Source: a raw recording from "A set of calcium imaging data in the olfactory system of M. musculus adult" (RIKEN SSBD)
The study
In vivo two-photon GCaMP imaging of the adult mouse olfactory system, from sensory neurons to mitral/tufted cells, comparing activity during nasal airflow (natural breathing, artificial sniffing or continuous flow) and during odors at several dilutions.

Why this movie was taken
It is one of many recordings, not chosen for what it shows, and may be uneventful. It films mitral/tufted cells of the olfactory bulb (dendrites in glomeruli, inferred) with amyl acetate 1:1000 and periodic airflow, one artificial sniff per 0.6 s; odor, dilution and airflow are inferred from labels (airflow also from the series' signals). GCaMP variant is not recorded. Both panels show the same 509 x 24 µm strip, 0.66 µm per pixel. Top: fluorescence, fixed contrast, lightly smoothed. Bottom: dF/F against the 41-46 s mean, 4 µm blur: black no change, red +30%, yellow +80%, white +150% or more, blue -25%, cyan -50%. 188 frames, 0.106 s apart, each the mean of 3 scans, cover 41.0-60.8 s of 315 s. Stimulus times are not recorded; the first of six presentations is put at about 48 s, inferred from sampled trials of the series. No motion or bleaching correction; detector offset not subtracted.

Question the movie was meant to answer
Does fluorescence in this strip change with the odor or the sniff cycle, and if so where, when and in which direction?

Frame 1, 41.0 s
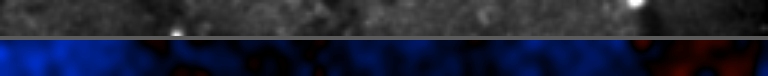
Mitral and tufted cells are the output neurons of the olfactory bulb. Each sends an apical dendrite into one glomerulus, where sensory axons carrying a single type of odorant receptor release glutamate onto it. Periglomerular and other local interneurons shape that drive with inhibition, so an odor can raise calcium in some glomeruli and lower it in others. Sensory neurons also respond to airflow itself, in part mechanically, so in other recordings each sniff can pace these cells without odor. GCaMP reports the resulting calcium, with its own kinetics smoothing fast spiking. Here one artificial sniff every 0.6 s spans about six frames, and amyl acetate should arrive near 48 s, which tests whether odor adds to, suppresses or retimes that rhythm.

For now the tissue is presumably odor-free. Dim, mottled neuropil, probably tangled dendritic tufts, fills most of the strip, with two compact bright profiles that could be somata or thick dendrites cut at its edge. Calcium signal sits modestly below the 41–46 s mean over much of the strip, most clearly at one end, while the dim tissue at the opposite end is slightly above it. That could be a trough between sniff-driven responses, but a single frame cannot separate this from slow drift or noise, especially where the tissue is dim.

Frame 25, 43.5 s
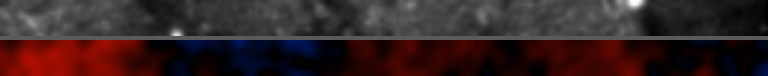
Before the expected odor, the mitral/tufted dendrites are already being driven rhythmically, probably by airflow. In the end segment that started low, calcium rises by 41.8 s to about a fifth above its mean, falls about as far below it by 42.7 s, and is high again at 43.5 s. Folded onto a 0.6 s cycle, these levels form one orderly rise and fall, so the low start now reads as a sniff trough rather than drift. The broad neuropil beyond the middle follows more weakly.

The segment beside the smaller bright profile runs out of step, slightly raised when its neighbors are at their lowest and slightly reduced at 43.5 s. It probably belongs to another glomerulus, where weaker sensory drive or stronger periglomerular inhibition delays or inverts the response. Structures hold their positions, which argues against lateral movement, though breathing-linked focus shifts remain possible. The dim far end also follows the sniff, but by only about 2% and with its small rises falling just after the end segment's troughs.

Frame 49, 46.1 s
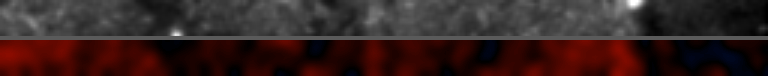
The end segment's dendrites keep cycling with no sign of an odor response, so airflow probably still paces them before the expected odor at 48 s. Calcium there is high at 43.5 and 44.8 s, clearly low at 44.0 and 45.7 s, and moderately raised again at 46.1 s. Folded onto 0.6 s, these samples again form one cycle, with a rise slightly faster than the fall. That asymmetry suits a brief burst of sensory glutamate, followed by calcium clearance and GCaMP unbinding.

The broad neuropil follows with smaller swings, up to about 10% either way, and keeps the same timing within a few hundredths of a second. The segment beside the small profile swings by only about 3%, close to noise in any single cycle, yet over repeated cycles it peaks about 0.2 s after the end segment. That is neither in step nor a true inversion, which would be a 0.3 s shift, so delayed excitation fits best, though an early sniff-locked reduction could look similar. The dim far end keeps its faint, differently timed rhythm.

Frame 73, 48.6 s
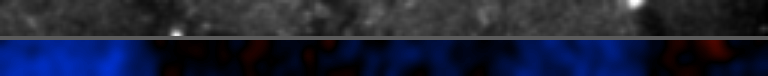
The sniff rhythm continues past 48 s, so any amyl acetate present by 48.6 s has not visibly added to or retimed it. The end segment's dendrites are raised at 46.1, 46.5 and 47.8 s and lowest at 46.9 s, and they peak once more near +24% at 48.4 s. The low values at 48.2 and 48.6 s fall on opposite sides of that peak, so they need not mean odor suppression. Folding gives a rise of just under 0.3 s and a fall slightly above it, with most of the climb in about 0.16 s. That mild asymmetry is consistent with brief sensory drive followed by calcium and sensor decay, which would round off any sharper spiking.

The segment beside the small profile dips at 46.5 s while the end segment is high, but stays near or slightly above its mean at 46.9 and 47.4 s. This favors a lag of roughly 0.2 s, probably from slower excitation or local inhibition, though its small swings are near noise. The domain beside the large profile keeps the end segment's timing.

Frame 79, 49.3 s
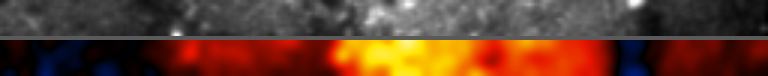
Amyl acetate has probably reached the receptors, and one inhaled pulse now drives mitral/tufted dendrites far beyond their airflow rhythm. After a shared low at 48.7 s, calcium rises first at 48.8 s in a sharply bounded middle domain about 90 µm wide, probably one glomerulus, and much of it exceeds +150% by 49.1 s. The end segment climbs alongside it from its trough to about +60%. The domain beside the large profile follows at 48.9 s and passes +100% at 49.1 s, while the small-profile segment jumps to about +50% only at 49.1 s. That order supports the suggested lag, and probably reflects receptor affinity and local inhibition.

The broad neuropil I treated as one unit is really at least two domains. By 49.3 s the end segment is back near its mean, while the middle stays above +70% and the large-profile domain near +40%, probably from stronger or longer glutamate drive. The surge begins on the normal upstroke of the sniff cycle, so odor seems to have boosted this inhalation's input. The steady bright profiles argue against movement. The dim far end brightens only to about +10%, and late, by 49.3 s.

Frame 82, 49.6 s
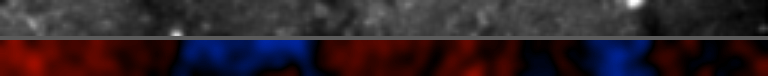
The big response switches off within one sniff, and the next inhalation does not repeat it. Calcium in the middle domain's dendrites falls from above +70% to about +7%, roughly halving every 0.1 s. So fast and smooth a fall suggests the glutamate drive had largely ended by 49.3 s, leaving calcium clearance and GCaMP unbinding to set the decline. The domain beside the large profile returns close to its mean.

Airflow still paces the end segment, but weakly: it dips only to about −10% at 49.4 s and climbs to about +10% by 49.6 s, less than half its earlier airflow swing. The middle domain keeps falling through the same phase in which it previously surged. Adaptation, feedback inhibition or a brief odor pulse could explain the missing repeat.

The small-profile segment sinks below its mean after the end segment has turned, again consistent with lag, though inhibition may add to it. A strip next to the large profile is reduced by up to 10% when it would normally be rising, while tissue across the boundary peaks late, near +14% at 49.4 s. Structures stay aligned within about 0.2 µm, so local suppression and a weak late response are likelier than a lateral shift, though focus could have changed.

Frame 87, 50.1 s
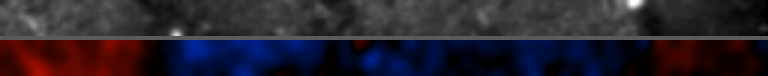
The end segment's dendrites complete another sniff cycle, back to their usual trough depth but with a weaker rise. Calcium falls from about +10% at 49.6 s to about −26% at 49.9 s, only slightly below its troughs before the surge, then climbs to about +10% by 50.1 s. Airflow drive is therefore returning, with no clear sign of added inhibition.

The middle domain instead sinks to about −8% and barely rises on this upstroke. Its weak airflow drive has probably been quenched by adaptation, feedback inhibition or afterhyperpolarization, and a second inhalation now passes without an odor surge.

The small-profile segment stays below its mean, lowest at 49.6 and 50.1 s and nearest it at 49.9 s. The usual late timing thus seems to ride on a level lowered by about 5%, which could reflect inhibition after the surge or loss of tonic drive.

Next to the large profile, the reduction deepens to about −21% by 49.9 s and nearly clears by 50.1 s, while the dim tissue across the boundary rises to about +11% and subsides. With lateral alignment held within about 0.2 µm, this opposed pairing probably reflects differently timed activity, or a focus change, rather than a sideways shift.

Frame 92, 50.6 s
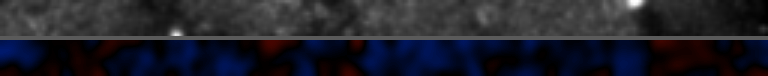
The end segment's dendrites complete another airflow cycle. Calcium peaks near +17% at 50.2 s, is at its mean within 0.1 s, bottoms near −24% at 50.5 s and recovers almost fully by 50.6 s. The trough comes 0.6 s after the last and is as deep as before the surge, while the peak is still a little low, so airflow drive has mostly recovered.

The middle domain stays below its mean, reaching about −10% at 50.5 s before starting to recover, and shows almost no peak with the 50.2 s pulse. Its airflow response is therefore depressed beyond the surge itself.

In the small-profile segment, a patch about 30 µm wide, with fainter spots beside it, instead brightens from 50.4 s, peaks near +20% at 50.5 s and is fading at 50.6 s, nearly opposite the end segment. Late excitation or rebound from sniff-locked inhibition could produce this; the same tissue also brightened late in some sniffs before the odor.

The domain beside the large profile barely rises at 50.2 s and dips broadly to about −11% at 50.5 s, in step with the end segment, so sniff-driven calcium is returning there too. Tissue across the boundary is faintly raised during that dip.

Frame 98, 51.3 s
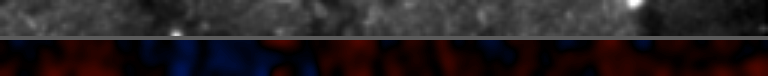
Airflow still drives the end segment's dendrites, whose calcium rises to about +15% by 50.8 s, falls over 0.3 s to about −25% at 51.1–51.2 s, and recovers just past its mean within 0.1 s. A fast glutamate burst followed by slower clearance still fits. Because the reference mean itself includes airflow responses, these troughs could reflect lapsed excitation rather than active inhibition. In other recordings, suppressed mitral/tufted calcium nearly always came with reduced glutamate input (PMC8059884).

In the small-profile segment, modest broad calcium at 50.8 s narrows to a patch about 30 µm wide that peaks near +40% at 51.1 s and fades by 51.3 s. Its return 0.6 s after the last peak makes late, sniff-locked excitation likely, from slower sensory input or rebound after inhibition; fine processes brighten with it.

The middle domain rises slightly at 50.8 s and dips by 51.1 s, so weak airflow pacing has probably returned, without the surge. The domain beside the large profile cycles more strongly in phase, supporting sniff-driven calcium there, although its peaks are still only a few percent above its mean.

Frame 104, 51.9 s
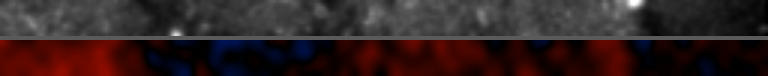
Airflow now paces all the main domains again, and no second odor surge appears. Calcium in the end segment's dendrites peaks near +14% at 51.4 s, falls to about −28% by 51.7 s, then rises back to about +12% at 51.9 s. Those peaks are still slightly lower than before the surge. The domain beside the large profile keeps the same phase with smaller swings.

The middle domain is near +8% at 51.4 s and +11% at 51.5 s, when the end segment is already down to +4%, so its sniff drive has clearly recovered from the loss after the surge. One slightly later peak does not show a fixed delay, because over many sniffs these domains keep nearly the same phase.

Only the small-profile segment is clearly late: its patch brightens to about +25% at 51.6 s and +20% at 51.7 s, for a third cycle. This timing, about 0.2 s behind its neighbors' peak, favors late excitation over simple inversion, though rebound remains possible. Tissue across the large profile's boundary again rises slightly as its neighbor dips, a faint rhythm of its own that lateral movement of a few hundredths of a micrometer could not produce.

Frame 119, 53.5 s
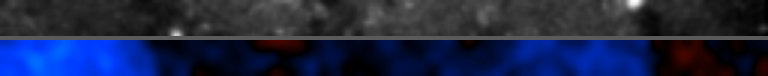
The sniff rhythm persists with no second odor surge, so inhaled air alone probably drives these mitral/tufted dendrites. In the end segment, calcium is near +18% at 52.0 s and +16% at 52.6 s, and about −20 to −26% at 52.2, 52.9 and 53.5 s. Folded onto 0.6 s, these samples still form one cycle. The troughs match those before the surge to within a few percent, so the odor, if present, has not lastingly changed this rhythm.

The middle domain keeps the same phase but now swings around a level about 3–4% above its reference, peaking near +12% at 52.6 s and hardly dipping below its mean. Its earlier crossing of the mean, at 52.5 s, follows from that raised level rather than from an earlier onset. A slow rebound after the post-surge depression, perhaps from added tonic drive or released inhibition, would fit.

The small-profile patch is faintly raised at 52.2 and 53.4–53.5 s as its neighbors dip, again late but weaker. The domain beside the large profile cycles between about −12% and +6%, its level lowered by 3–4%, the opposite of the middle domain. Tissue across the boundary rises slightly during those dips.

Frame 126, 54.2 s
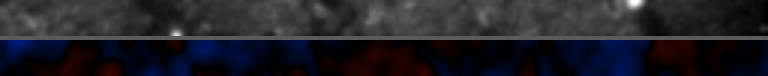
One airflow cycle passes with no second odor surge, so the sensory axons probably still deliver only a brief glutamate burst per sniff. In the end segment's dendrites, calcium recovers partly by 53.6 s, reaches about +20% by 53.8 s, then falls to about −24% at 54.1 s, 0.6 s after the last trough, before returning to its mean within 0.1 s. Peak and trough are now both close to their size before the surge, which suggests that the airflow response has recovered without a lasting reset.

The middle domain rises with the end segment to about +13%, and both have fallen to a few percent above their means by 53.9 s. It then sinks only to about −7%, so a slightly raised level, not a longer response, sets it apart. The domain beside the large profile peaks near +6% at 53.8 s and dips to about −12%, keeping the same timing. Tissue across the boundary stays slightly raised through most of the cycle, too weakly to separate its late rhythm from slow drift. The small-profile segment shows no clear late peak; its late excitation has faded into noise.

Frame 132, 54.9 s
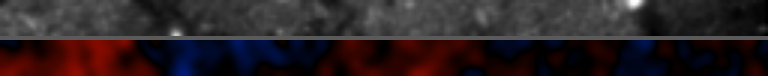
Airflow still drives one calcium pulse per sniff, without a second odor surge. The end segment's dendrites climb from near their mean to about +21% at 54.4 s, sink to about −20% by 54.7–54.8 s, then jump back to about +10% within 0.1 s. Both extremes match the cycles before the surge, so neither bleaching nor stronger inhibition need be invoked here; a regular burst of glutamate and its clearance are enough.

The middle domain peaks with the end segment at 54.4 s. It stays about 3% above its mean at 54.6 s, when the end segment is already about 5% below its own, but the middle's whole cycle still rides slightly high, so this does not show longer drive.

The small-profile segment dips by about 3% at 54.3 and 54.9 s, on successive upstrokes of its neighbors. That supports inhibition recruited early in each sniff, perhaps by periglomerular cells, although slow decay of a delayed response would look similar. Its late excitation remains barely detectable.

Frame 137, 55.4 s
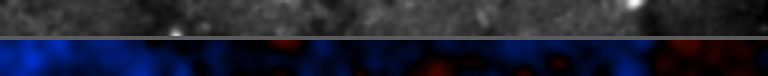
Airflow drives another calcium pulse without a second odor surge, and the main domains share its timing while differing in size and level. The end segment's dendrites peak near +22% at 55.0 s, are below their mean by 55.2 s, reach about −26% at 55.3 s and recover partly by 55.4 s. The domain beside the large profile peaks at only about +5%, returns to its mean by 55.1 s and is reduced by 55.2 s. The middle domain peaks near +10%, is at +5% at 55.1 s, much like the end segment, and dips at 55.3 s, so all three probably receive one short burst of sensory glutamate.

The small-profile segment is slightly reduced on its neighbors' upstroke, then a small patch reaches roughly +20% at 55.3 s as they bottom out. That is eight 0.6 s cycles after its 50.5 s peak, so its late response had weakened rather than disappeared. Early inhibition with rebound, or late excitation, would fit.

Tissue across the large profile's boundary is faintly raised during its neighbor's dip but not its peak, which weakens slow drift as an explanation; a weak late response or a focus change remains possible.

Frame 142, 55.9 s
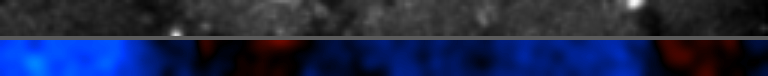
Inhaled air drives one more calcium pulse, still without a second odor surge. The end segment's dendrites rise from about −11% to +15% within 0.1 s, peak near +17% at 55.6 s, are back at their mean by 55.7 s and sink to about −28% by 55.9 s. That matches a brief glutamate burst followed by clearance. The domain beside the large profile keeps this timing, now with a positive peak near +8%, so its weaker pulse last cycle was probably sniff-to-sniff variation. The middle domain peaks near +9% and is about 2% above its mean at 55.7 s, too little above its neighbors to show longer drive.

The small-profile segment stays near its mean while its neighbors peak, then a patch recovers to about +13% by 55.9 s as they bottom out. Early inhibition with release, or late excitation, still fits. Tissue across the large profile's boundary is raised by 3–4% at 55.4 and 55.9 s, but not at 55.8 s when its neighbor is already low. It therefore trails that dip by about 0.1 s rather than mirroring it, which a simple shift explains poorly; a weak late response remains possible.

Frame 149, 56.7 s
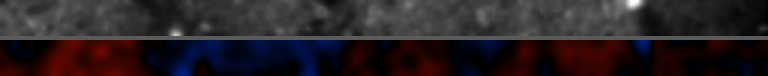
Airflow drives another full calcium pulse and starts the next, with no second odor surge. The end segment's dendrites climb from about −28% at 55.9 s through −5% to +17% at 56.2 s, are back near −24% at 56.5–56.6 s, and reach about +7% by 56.7 s. The middle domain is a couple of percent above its mean at 56.1 s, while the end segment is still just below its own. The middle swings far less, so this small difference is not evidence that its sensory drive starts earlier.

The small-profile segment is again reduced by 3–4% on both upstrokes, at 56.1 and 56.7 s. This time it turns positive by 56.3 s, while its neighbors are still high, and shows almost no late patch at their trough. Simple inversion therefore fits poorly; early inhibition overtaken by delayed excitation fits better, though these swings are close to noise.

Tissue across the large profile's boundary is at its mean at the 56.5 s trough and faintly raised at 56.6–56.7 s, again about 0.1 s later. A weak, late sniff-locked signal could explain that, but it barely exceeds noise within one cycle.

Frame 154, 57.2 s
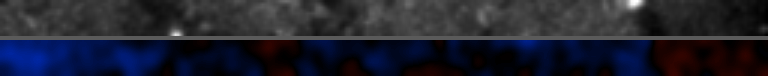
Airflow drives another complete calcium pulse without a second odor surge. The end segment's dendrites reach about +22% at 56.8 s, keep less than half of that at 56.9 s and fall to about −25% by 57.1 s, 0.6 s after the last trough, before starting to recover. The cycle is about the size seen before the surge, so one sniff still evokes much the same glutamate burst, and the domain beside the large profile shares its timing. The middle domain is near +8% at 56.9 s and dips only to about −7%; its small swing leaves relatively more calcium just after the peak, a weak hint of longer drive at most.

The small-profile segment is slightly reduced on its neighbors' upstroke, turns weakly positive at 56.9 s, and a patch reaches nearly +20% at 57.1 s as they bottom out. The late patch, nearly absent last cycle, has thus returned, so the strength of late excitation, or of release from inhibition, probably varies between sniffs.

Tissue across the large profile's boundary is faintly raised from 57.0 s and stays so as its neighbor recovers, so it does not simply mirror that domain; a weak late response or slow drift remains possible.

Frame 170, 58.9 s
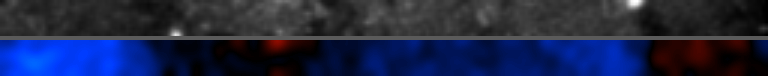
Airflow paces nearly three more cycles without a second odor surge, and the rhythm remains strong more than 9 s after the first. The end segment's dendrites reach about −24% at 57.7 and 58.9 s, two cycles apart, with intervening highs near +22% at 58.0 s and +25% at 58.6 s. Those values match the cycles before the surge, so there is no progressive rundown of the sensory drive. At 57.5 s the middle, large-profile and end domains are all within about 2% of their means, so they fall together.

The small-profile patch brightens to about +15 to +20% at 57.7, 58.3–58.4 and 58.9 s, as its neighbors bottom out, but is reduced at 57.5 s, so its onset varies. Release from inhibition or late excitation still fits.

Tissue across the large profile's boundary is raised by 3–6% near each low and is near its mean at 57.5, 58.0 and 58.6 s, so it looks sniff-locked. The large profile itself holds its position too steadily for sideways motion to cause this, leaving a weak, late response or a small focus change as the plausible causes.

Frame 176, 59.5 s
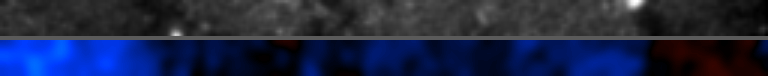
Inhaled air drives one more complete calcium pulse without a second odor surge. The end segment's dendrites climb from about −24% at 58.9 s to +17% at 59.1 s, hold that at 59.2 s, then sink through their mean to about −24% by 59.5 s, 0.6 s later. The domain beside the large profile is already patchily positive at 59.0 s, while the end segment is still below its mean. Both have covered just over half of their own swing by then, so they probably receive sensory glutamate together. The middle domain peaks near +10% at 59.2 s and is only about 3% above its mean at 59.3 s, when its neighbors are at theirs, too small a difference to establish longer drive.

The small-profile segment is again reduced by about 3% on the upstroke, but its late patch is faint at 59.4–59.5 s, so that response varies between sniffs. Tissue across the large profile's boundary stays raised through 59.1 s and fades by 59.3 s, lagging its neighbor rather than mirroring it; a weak late response or focus change remains possible.

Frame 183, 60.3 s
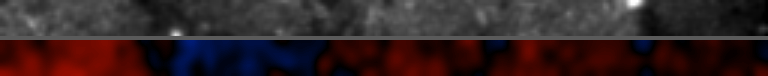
Inhaled air drives another full calcium pulse and starts the next, still without a second odor surge. Calcium in the end segment's dendrites climbs from about −24% at 59.5 s to its mean at 59.6 s and about +20% at 59.8 s, is back near −25% by 60.1 s, and jumps from about −18% to +13% between 60.2 and 60.3 s. Eleven seconds after the surge, peaks and troughs are within a few percent of their earlier values, so release between sniffs and local inhibition need not have changed lastingly. At 59.9 s the middle domain is near +6% and the domain beside the large profile near +2%, while the end segment is still near +11%, so they decay largely together.

The small-profile segment is reduced by 4–5% on both upstrokes, turns weakly positive at 59.9 s and shows only a faint patch at 60.2 s. Its early reduction is now more dependable than its late patch, which suits early inhibition, though slow decay of a delayed response remains possible. Tissue across the large profile's boundary stays faintly raised as its neighbor recovers, so simple mirroring again fits poorly.

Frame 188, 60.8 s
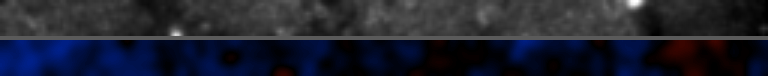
The last cycle recorded is again an airflow pulse without a second odor surge. Calcium in the end segment's dendrites peaks near +22% at 60.4 s, is only slightly raised at 60.5 s, sinks to about −26% by 60.7 s and has recovered more than half of that by 60.8 s. The trough comes 0.6 s after the last, consistent with brief glutamate release followed by clearance.

The domain beside the large profile has returned to its mean at 60.5 s, and is patchily below it next to the profile, while the middle and end segments are still slightly raised; all three bottom out together at 60.7 s. The small-profile segment is slightly reduced early, turns weakly positive at 60.5 s and then dips with its neighbors except for a faint patch, so its early reduction remains the more consistent feature.

Overall, sniffing modulates calcium throughout, nearly in step in the three main domains and about 0.2 s later in the small-profile segment. Amyl acetate probably caused the single surge near 49 s and perhaps the small shifts in level over the next few seconds, but the airflow rhythm itself kept its size and timing. Without stimulus times, one presentation cannot prove either link.

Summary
Mitral/tufted dendrites receive glutamate from sensory axons in glomeruli, and local interneurons shape that drive; GCaMP reports the resulting calcium. From 41 s the end segment cycled every 0.6 s, matching the artificial sniff, from about +22% to −24%. The rise took just under 0.3 s and the fall slightly longer, as expected from brief glutamate release followed by calcium clearance and sensor decay. At 48.8–49.1 s, near the expected odor onset, a middle domain about 90 µm wide, probably one glomerulus, exceeded +150% over much of its area. The end segment (about +60%) and the domain beside the large profile (above +100%) joined it, and the small-profile segment followed at 49.1 s with about +50%. The end segment was near its mean by 49.3 s and the middle domain near +7% by 49.6 s. The surge never recurred. The middle domain's weak airflow response lapsed, then returned by 50.8–51.5 s. The end segment's swing was less than half its usual size for one cycle after the surge, then continued to 60.8 s with nearly its earlier size and the same timing.

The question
Partly answered. Sniff-cycle modulation is clear: the end segment rises and falls every 0.6 s (for example, troughs at 49.9 and 50.5 s, peaks at 59.8 and 60.4 s). The middle and large-profile domains share its phase within about 0.02 s, with swings of 8–10% either way. The small-profile segment swings by only 2–3% and peaks about 0.17–0.19 s later, before and after the surge alike. An odor effect is probable but unproven: one strong increase at 48.8–49.6 s, largest in the middle domain, followed by small level changes. No sustained or repeated large odor response appears, and the airflow rhythm was not retimed. Without recorded stimulus times, and with one presentation, a spontaneous or mechanically evoked surge cannot be excluded. The dim far end brightened late, by up to about +14% at 49.4 s, and carries a faint 2% sniff rhythm of its own. Lateral shifts of a few tenths of a micrometer or less cannot explain these changes, but a focus change could.

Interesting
1. After the surge, the domains' levels drifted apart although their rhythms stayed locked. The middle domain sank by about 5%, then rode 3–4% high near 52–53 s and settled toward its reference by about 56 s, while the large-profile domain stayed 3–4% low until about 53 s and recovered by about 58 s. Changed tonic glutamate or inhibition could explain this. I am fairly sure of the changes, but not of their cause or link to odor. Compare all six presentations with blank trials, and image glutamate release alongside calcium.

2. Only one inhalation evoked a surge, and the middle domain then briefly lost its airflow response. Receptor adaptation, presynaptic inhibition or a brief odor pulse would fit; in other recordings, glutamate input to these cells can adapt or be suppressed over successive inhalations (PMC8059884). The single surge is clear; its mechanism is a guess. Measure odor with a photoionization detector and image sensory axon terminals alongside.

3. The small-profile segment dipped early in many sniffs, and a patch about 30 µm wide often brightened late, as its neighbors bottomed out, most strongly at 51.1 s (near +40%) but also before the odor. This suggests delayed excitation, or early inhibition with release. I have good confidence in the average delay and less in any single cycle. Average by recorded sniff phase, vary sniff frequency to separate delay from inversion, and silence periglomerular cells.

